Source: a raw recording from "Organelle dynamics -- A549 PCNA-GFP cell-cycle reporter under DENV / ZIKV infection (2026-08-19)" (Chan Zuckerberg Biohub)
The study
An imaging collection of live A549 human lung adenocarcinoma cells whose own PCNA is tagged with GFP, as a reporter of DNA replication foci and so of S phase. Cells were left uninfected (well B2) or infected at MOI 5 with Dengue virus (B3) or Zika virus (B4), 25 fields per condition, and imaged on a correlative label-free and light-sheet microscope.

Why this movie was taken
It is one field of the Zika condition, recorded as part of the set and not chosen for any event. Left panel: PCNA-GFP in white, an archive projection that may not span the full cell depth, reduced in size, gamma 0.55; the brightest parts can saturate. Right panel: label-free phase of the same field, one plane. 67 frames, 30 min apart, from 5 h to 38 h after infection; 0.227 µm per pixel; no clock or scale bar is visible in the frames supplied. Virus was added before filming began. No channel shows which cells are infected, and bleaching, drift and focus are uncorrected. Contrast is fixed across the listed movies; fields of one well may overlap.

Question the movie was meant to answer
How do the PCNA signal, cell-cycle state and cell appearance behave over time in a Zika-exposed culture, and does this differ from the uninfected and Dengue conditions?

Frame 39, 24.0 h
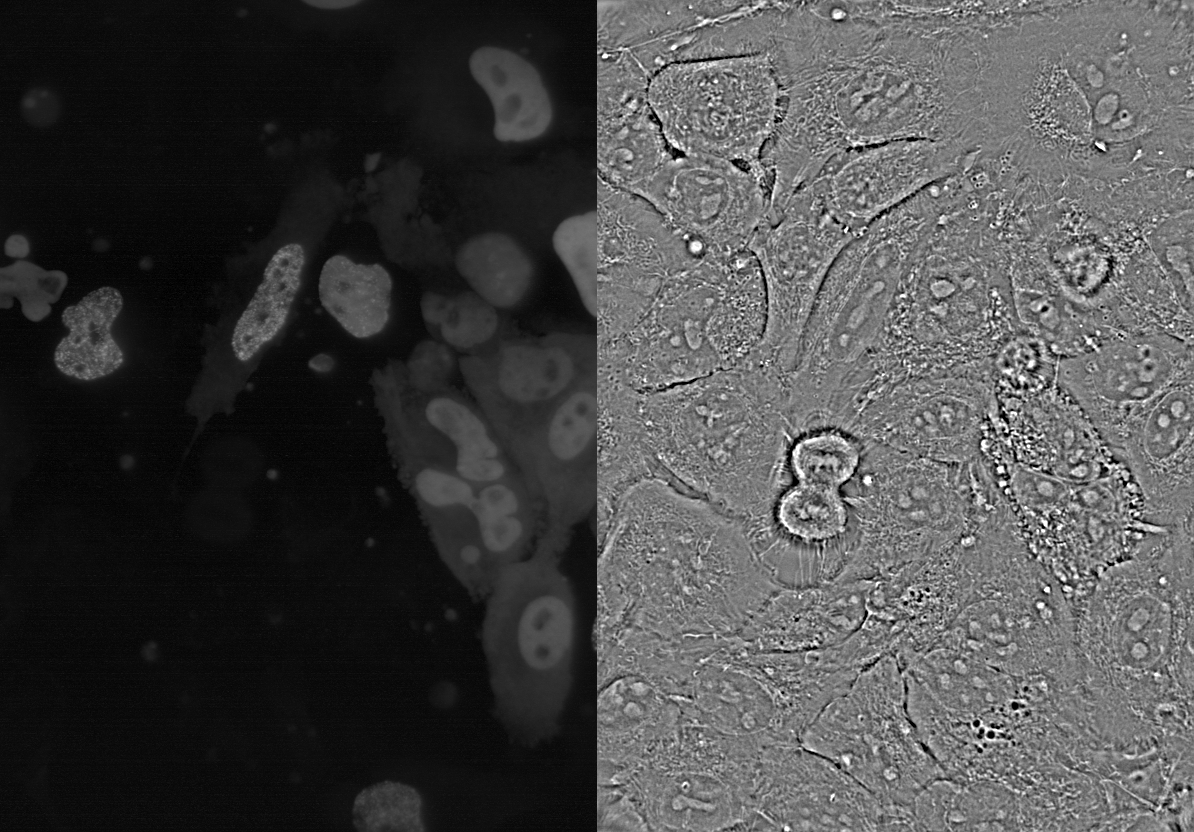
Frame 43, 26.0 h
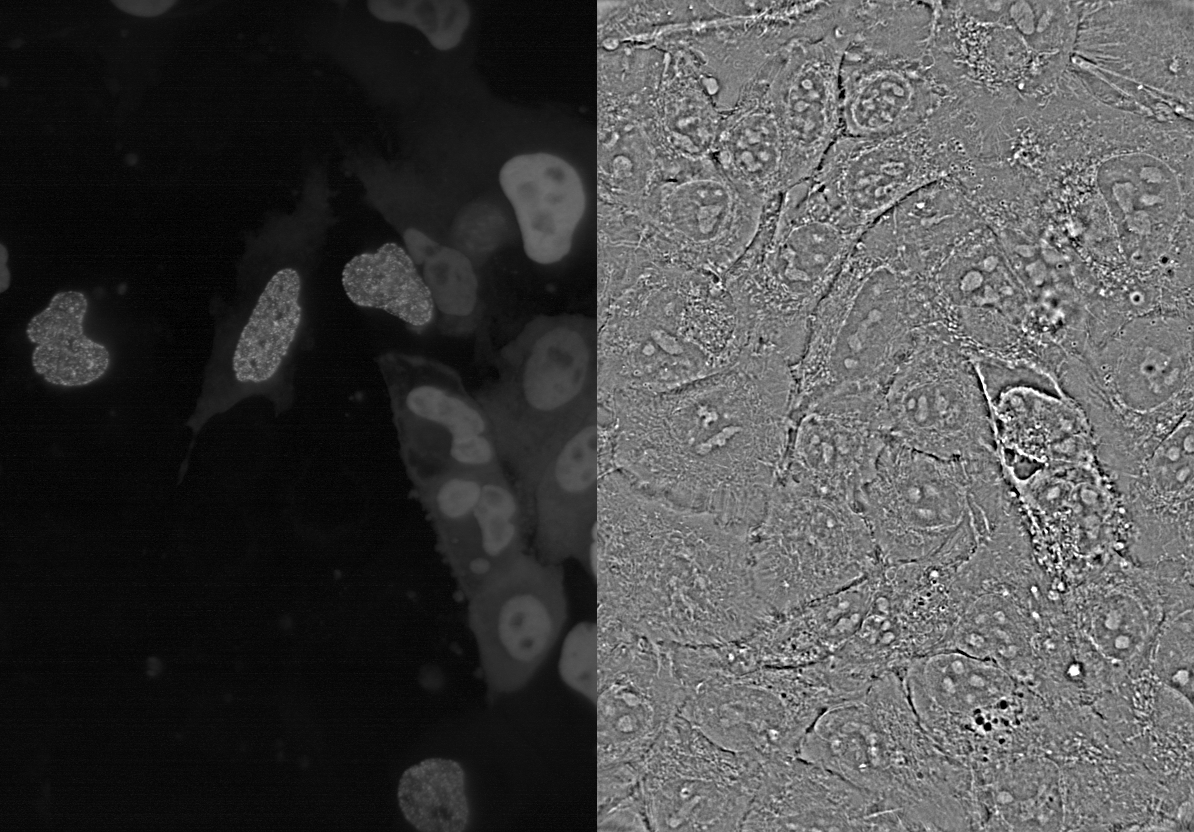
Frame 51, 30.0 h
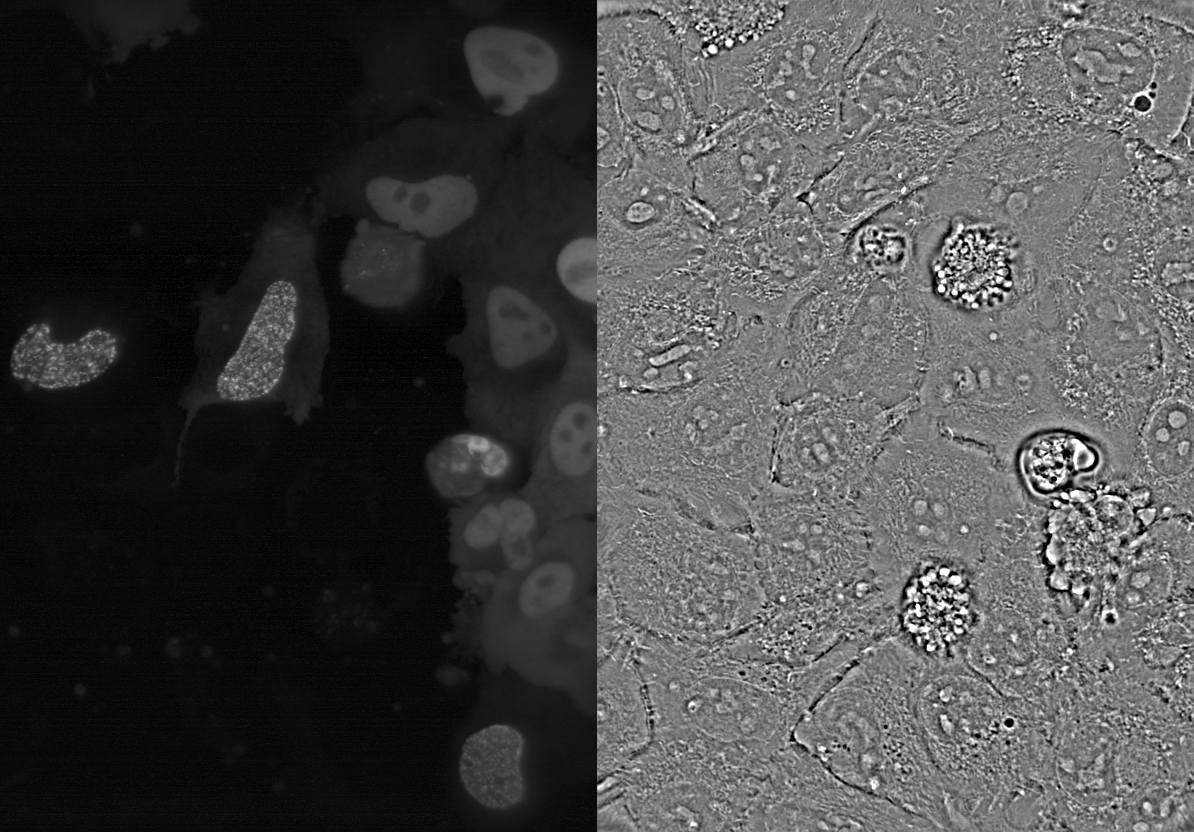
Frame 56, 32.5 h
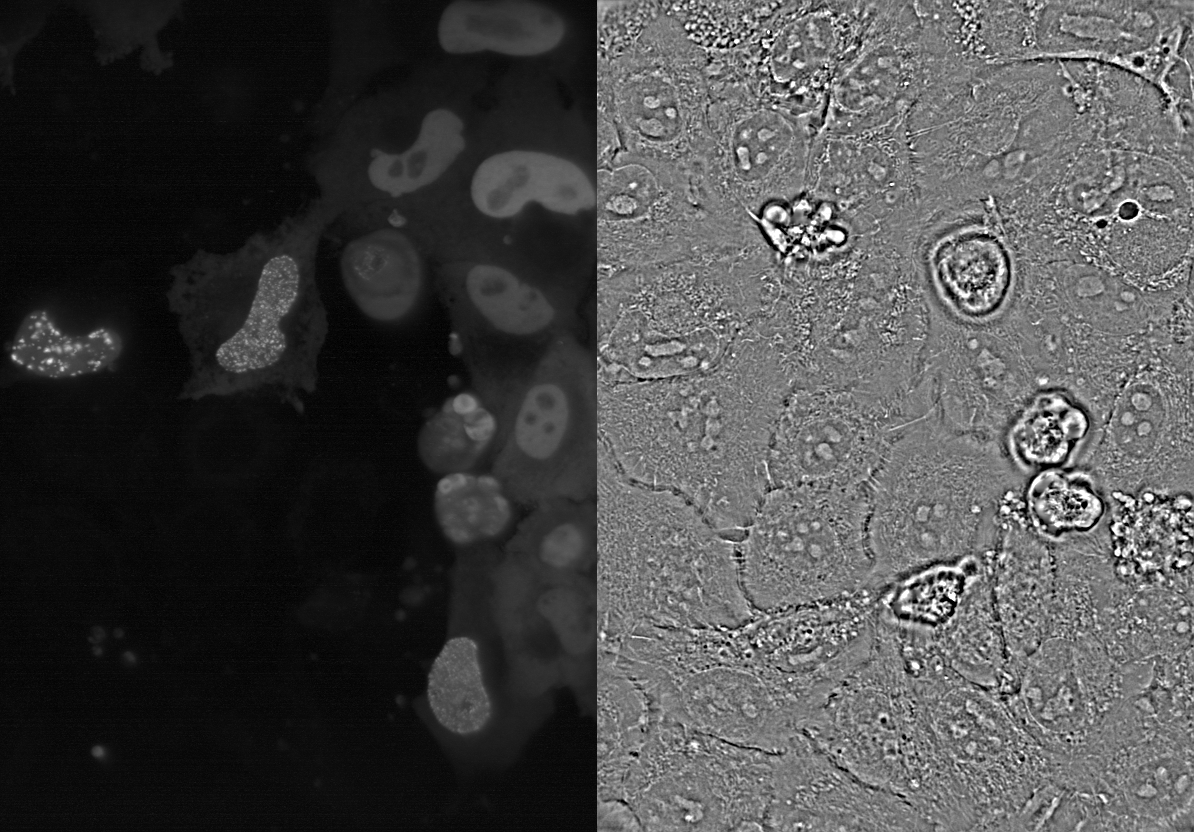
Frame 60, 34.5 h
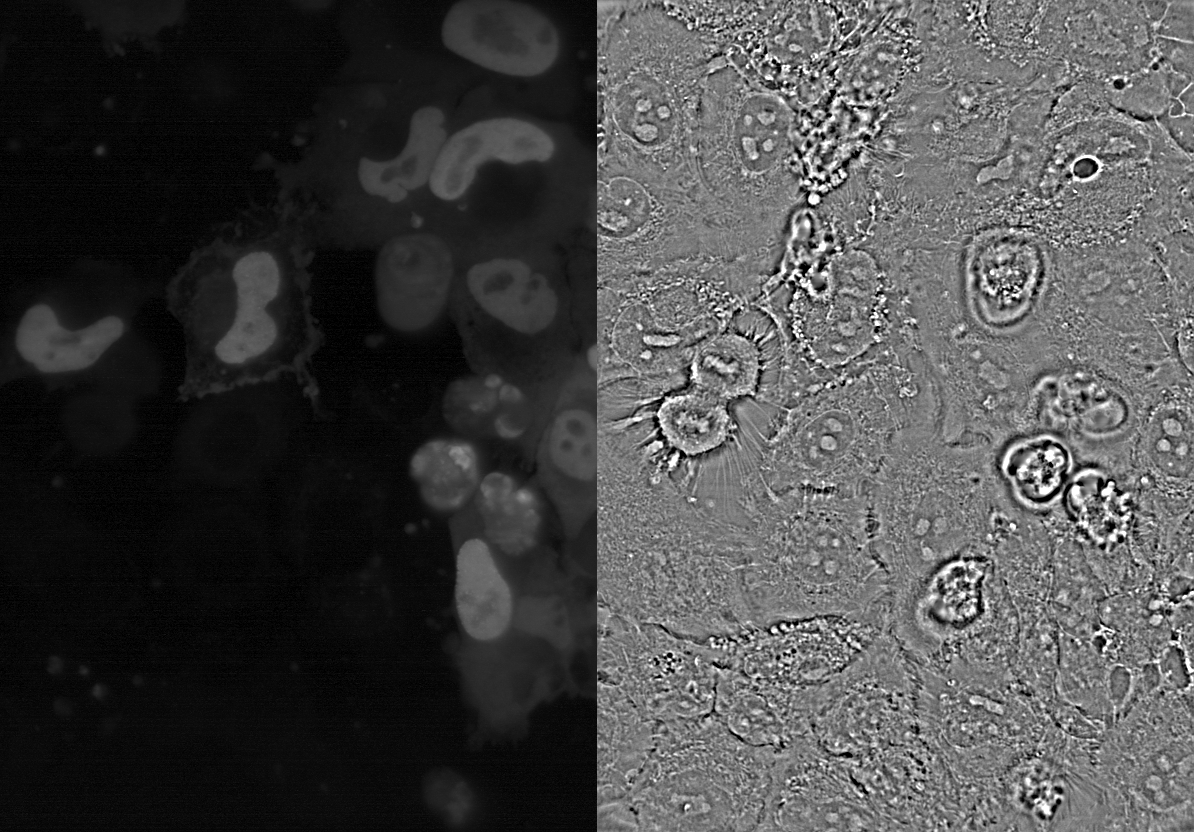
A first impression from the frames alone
New S-phase entry seems to stop after about 20.5 h, while S phases already running and mitoses continue. Seen: the mid-left sisters, born near 11 h, load replication foci 8.5 and 9.5 h later. Both daughters born at 22.5-23 h can be followed next to their neighbours, and they keep smooth PCNA until 37-38 h, about 15 h, with no foci in any frame supplied. The binucleate cell's daughters, born at 13.5 h, also show none before dying at 27 and 30 h. The last clear smooth-to-foci entry of a labelled cell is at 20-20.5 h; later nuclei with foci had started earlier or entered from outside the field. Inference: a late G1 block may be masked because S phases of 10-13 h keep some nuclei focus-positive until 33 h. The S-phase fraction at 30-34.5 h would then count old entries and hide a difference from uninfected cells. Crowding or cumulative light are rivals, and few lineages are available.

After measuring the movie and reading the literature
Fewer late DNA replication starts under Zika
In three films of Zika-exposed lung cells 0 of 19 detected starts of DNA copying came after 25 hours, against 9 of about 28 in three uninfected films, but the two daughter cells that prompted the idea prove nothing because uninfected cells can wait as long.

What is missing comes first. The decisive test, birth-to-S times with unfinished and dying cells treated as censored, was not done: too few lineages are complete. No channel marks infection, and Dengue was not examined. A viral G1 block is therefore not shown.

The first reader saw two sisters, born at 22.5-23 h, that never built replication foci, and proposed that S entry stops after about 20.5 h while older S phases run on. The cells are as described: 2 of 2 stay smooth to about 38 h. The index of one rises to 0.12 late, which by eye is nucleoli and nuclear edge. The same measure rises two- to sixfold when the mid-left sisters enter S.

The pair carries no weight for a block. In an uninfected field two sisters born at the same clock time are smooth for the same 15 h, another cell for 19.5 h, and elsewhere a daughter enters S only 23.5 h after birth. A published A549 PCNA line shows about 21% of cells leaving mitosis into a p21-dependent resting state. The stop time is also too early: Zika fields have entries at 22.5 and 24.5 h.

The wider pattern is more interesting. After 25 h I found 0 of 19 entries in three Zika fields and 9 of about 28 in three uninfected ones; by field 0,0,0 against 5,2,2. That cut was chosen afterwards; at the reader's 20.5 h it is 2 of 19 against 13 of 28. Against this reading: the early entry rate was already lower in Zika, four of the nine late uninfected nuclei are cut by the edge, two are sisters, one doubtful 30 h Zika nucleus was excluded, and the detector missed a faint Zika entry. The focus-positive fraction overlaps between conditions, as expected if long S phases mask fewer starts.

Could the processing produce it? Half-hour sampling hardly could, as S lasts hours. The projection may not span the cell depth, and bleaching and focus are uncorrected, so faint or raised foci in late, crowded Zika cells could be lost; foci of ongoing S phases remain readable there, which makes this a partial explanation at most.

I put a real late fall with Zika exposure at 50% and a true G1 hold, rather than death of candidate cells, at 30%. These counts cover six fields from two wells only. The record reports none of this. Beyond PMC11876327, what is new is the late lack of entries under Zika.

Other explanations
A. Competing death, 30% as main cause. For: the binucleate cell's daughters die at 27 and 30 h; P in 0017 dies near 31 h after about 16 h smooth; many deaths in 0109. Against: some smooth Zika nuclei survive to 38 h (N2 in 0017, about 26 h smooth; both focal daughters to 37-38 h).
B. Well, clone or lineage variance, 35%. For: single well per condition, sisters enter together, uninfected fields vary (5,2,2) and early rates already differ. Against: consistent direction in six fields.
C. Crowding or cumulative light, 7%. Against: uninfected cells under the same schedule enter S at 30-37.5 h, including two sisters born at 23 h entering at about 31-32 h. Local density was not measured.
D. Missed foci, 10%. For: R1 in 0109 has bright foci in about one frame and was missed by the detector; nucleus Q in 0017 loses visible foci for frames 48-50 and regains them. Against: ongoing S phases are readable in the same late Zika frames.
E. Smooth nuclei that are G2: possible for unlabelled histories; excluded for the focal pair, whose birth was seen.
A, B and D can act together, so these do not sum to one.

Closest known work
Nearest opened: PMC11876327 (opened in passages): A549 with endogenous mRuby-PCNA filmed live; about 21% of cells drop CDK2 activity after mitosis, p21-dependently; p21 loss shortens G1. Same: cell line, kind of reporter, prolonged smooth G1. Differs: no virus. What is left as new is only the late lack of S entries in Zika-exposed fields, 0 of 19 against 9 of about 28.
PMC5464964 (opened in passages): endogenous PCNA as all-phase reporter; no virus.
PMC9606669 (opened in passages): Zika in A549 and RPE, DNA-PKcs and innate response; the passages retrieved give no S-entry timing.
PMC3360651 (abstract only): RSV matrix protein, p53-dependent G1 arrest in A549; same cell and kind of effect, other virus.
PMC6104138 (abstract only): coxsackievirus A6 G0/G1 arrest.
PMC9093132 (abstract opening only): Zika, DNA damage and unscheduled mitosis in neural progenitors; other cell and phase.
PMC5364389 (abstract only): damage in the mother's S phase lengthens daughter G1 through p21; possible mechanism, not tested here.

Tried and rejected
Threshold segmentation filled cytoplasm and a local-reference version over-split nuclei, so exposure counts are rough; lineages were followed with hand anchors, and the tracker printed gap warnings on several, checked by thumbnails. E2 in 0053 reads 0.11-0.15 at frames 39-45 through drift onto a neighbour; images show it smooth. Nucleus Q in 0017, flagged as a 30 h Zika entry, had foci at frames 42-47, looked smooth at 48-50 and showed foci again at 51; I do not count it as a new entry. If it were counted, Zika would have 1 of 20 late. Blebs, edges, dying cells and duplicates were dropped by eye, unblinded. A folder other9 that I had not opened was already in the sandbox and a blanket script printed its brightness percentiles; its images were not viewed or used. No survival curve: too few complete lineages.

